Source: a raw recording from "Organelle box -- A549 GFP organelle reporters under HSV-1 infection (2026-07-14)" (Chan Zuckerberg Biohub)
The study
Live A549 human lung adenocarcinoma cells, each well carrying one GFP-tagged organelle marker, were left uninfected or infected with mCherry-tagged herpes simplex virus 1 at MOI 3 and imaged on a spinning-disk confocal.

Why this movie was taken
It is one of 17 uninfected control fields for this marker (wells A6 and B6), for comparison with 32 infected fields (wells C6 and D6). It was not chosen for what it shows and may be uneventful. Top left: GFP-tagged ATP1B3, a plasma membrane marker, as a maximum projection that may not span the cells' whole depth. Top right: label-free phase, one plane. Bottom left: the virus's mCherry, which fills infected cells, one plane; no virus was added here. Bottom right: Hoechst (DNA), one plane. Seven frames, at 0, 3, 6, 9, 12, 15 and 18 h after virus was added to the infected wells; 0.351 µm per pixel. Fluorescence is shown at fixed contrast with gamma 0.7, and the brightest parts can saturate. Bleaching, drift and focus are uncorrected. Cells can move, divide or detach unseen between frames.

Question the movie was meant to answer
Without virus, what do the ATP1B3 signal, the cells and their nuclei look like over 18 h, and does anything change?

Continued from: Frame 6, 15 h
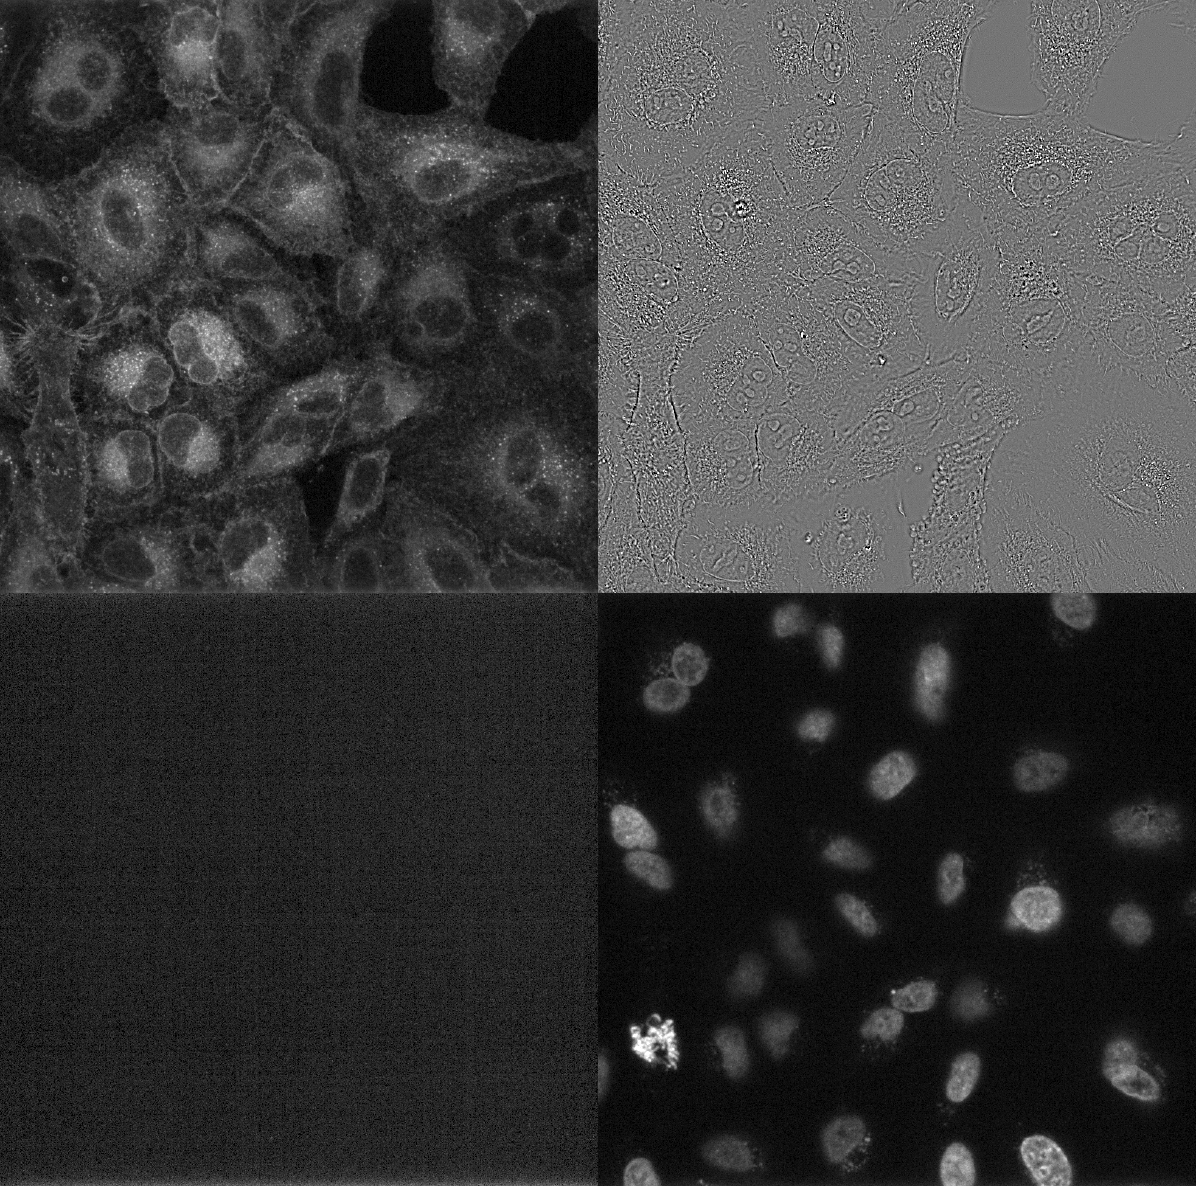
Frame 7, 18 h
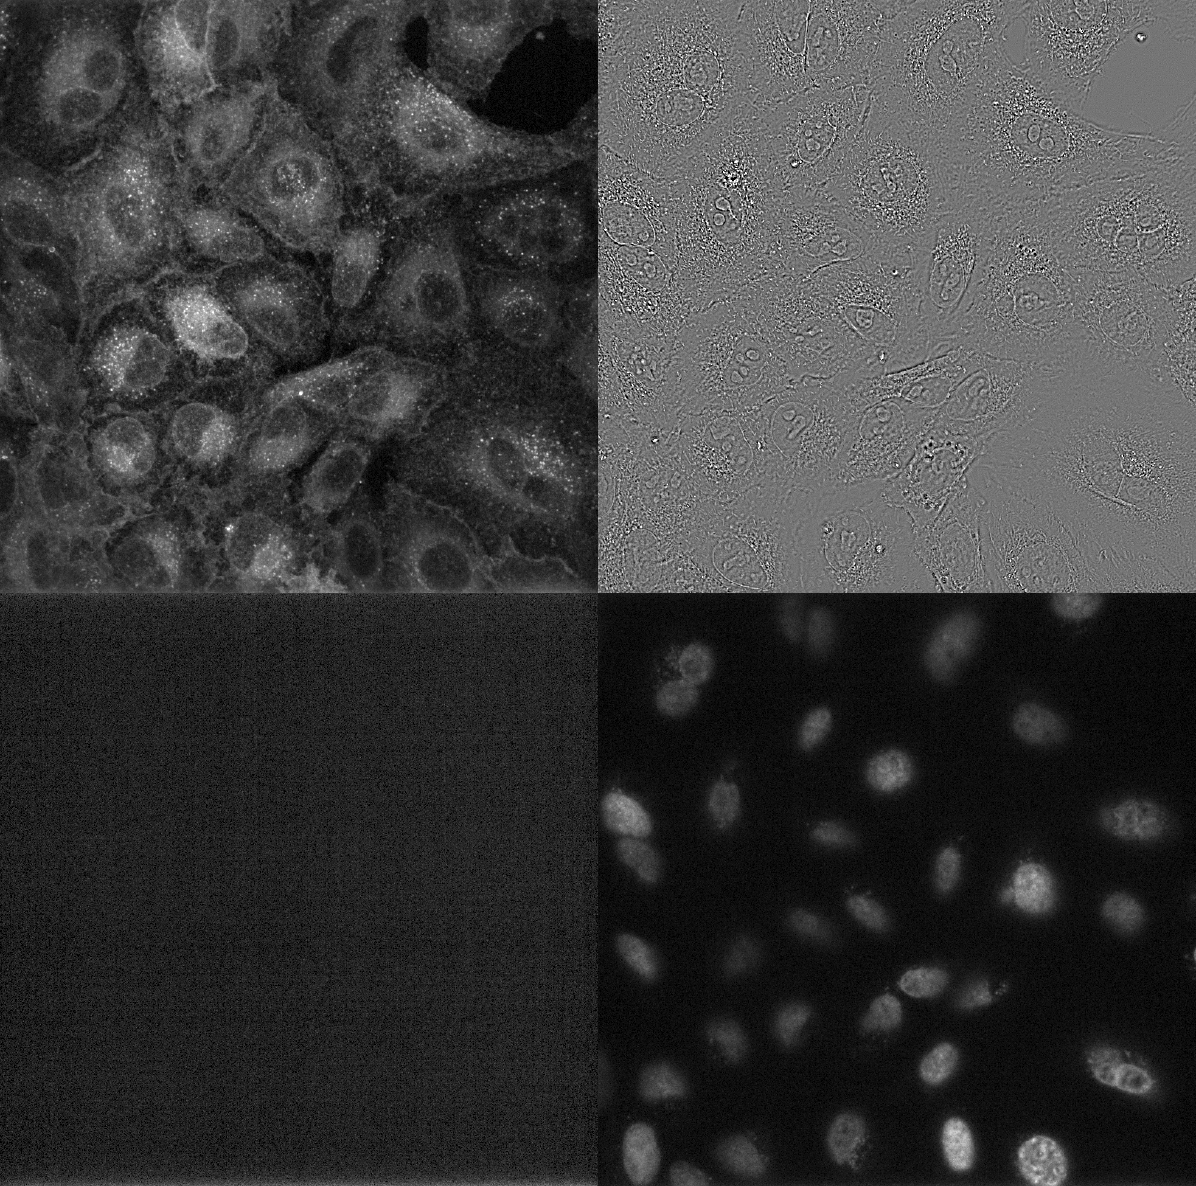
The cell caught in mitosis at 15 h has probably completed division. Its ragged chromosome ring is gone, and two smooth, smaller nuclei now lie about 45 µm apart on either side of its place. The narrow cell body and its retraction fibres have been replaced by broad, low cells with faint ATP1B3, as expected if daughters rebuilt their nuclear envelopes and adhesions and re-spread within three hours. The separation of the sisters was not seen.

Spreading continues: cells shrink the upper gaps, one to a sliver. In the lower gap a narrow cell has slid across and covered most of the opening, while a dark strip has appeared on its other side, so the space moved as much as it closed. A central nucleus and one at lower right have become rounder and coarsely granular, perhaps early prophase, although neither shows distinct chromosomes.

ATP1B3 puncta still collect beside nuclei, while many Hoechst signals dim unevenly, probably through focus or nuclear height. mCherry remains at background. Over 18 h, uninfected cells crowd the sheet by division and migration; temporary narrowing, fibres, irregular nuclei and shifting puncta are therefore baseline behaviour, not evidence of infection on their own.

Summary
These uninfected A549 cells live as a loose, motile epithelial sheet. ATP1B3, the β3 subunit of the Na,K-ATPase, marks their surface, contacts and an internal pool of puncta, probably pump in endosomal traffic. Known pump activity sustains the Na⁺ and K⁺ gradients that set membrane potential and cell volume; this movie shows only where the subunit is.

At 0 h, ATP1B3 sharply outlined many cells, and bright puncta lay beside their nuclei. By 6 h the cells had crawled, flattened and closed most small gaps, while contacts and many puncta had dimmed. By 9 h one cell bridged the large gap, and paired smaller nuclei indicated two probable divisions. A nucleus with condensing chromatin at 9 h had given way to two by 12 h. At 15 h one cell was in probable prometaphase, narrowed with retraction fibres; by 18 h two separated nuclei flanked its place. Some spaces reopened as cells pulled back, notably at 12 h, but overall open space fell from about 26% to 8% of the field.

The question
The movie answers the question clearly for this field's cells and nuclei, but partly for ATP1B3. The cells stay largely adherent, migrate and divide (about seven probable divisions, by 9, 12, 15 and 18 h), and the sheet fills in, as it does in the two other uninfected fields examined. Most nuclei remain oval and textured, although paired, lobed and indented ones occur throughout. ATP1B3 shifts from crisp contacts and puncta at 0 h to fainter outlines: the typical cell signal falls by about a third by 9 h and then levels off, and puncta density falls by more than half by 6 h. The other two uninfected fields show a similar fall in puncta and a smaller fall in signal. Bleaching, focus and cell flattening prevent reading this as loss of protein. mCherry stays at background in the cells; the only faint signal, in a transient clump at 12 h, was probably autofluorescence or bleed-through.

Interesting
1. A four-cell cluster arising from two probable divisions shows strong juxtanuclear ATP1B3. Both parent cells already carried such a patch, among the brightest in the field, before dividing, which favours an inherited pool or high expression over pump held back during re-spreading. I am fairly sure of the pattern, unsure of the compartment. Test with Golgi and Rab11 markers, surface labelling of the pump and lineage tracking every 10 minutes.

2. The cell at upper left and the large cell at lower right each keep two nuclei throughout, without visible division. A cell at the right keeps a group of three or four nuclei or deep nuclear lobes throughout. They may be multinucleate cells from failed cytokinesis, perhaps arrested. I am moderately sure of multinucleation, unsure of arrest. Test with a membrane z-stack, DNA content, and FUCCI or p21.

3. A small Hoechst body accompanies one nucleus right of centre from at least 3 h to 18 h, with an ATP1B3-poor compartment of matching size beside that nucleus in most frames. It could be a micronucleus from missegregation, or a nuclear lobe. I am moderately sure. Test with lamin, centromere and cGAS staining in z-stacks.

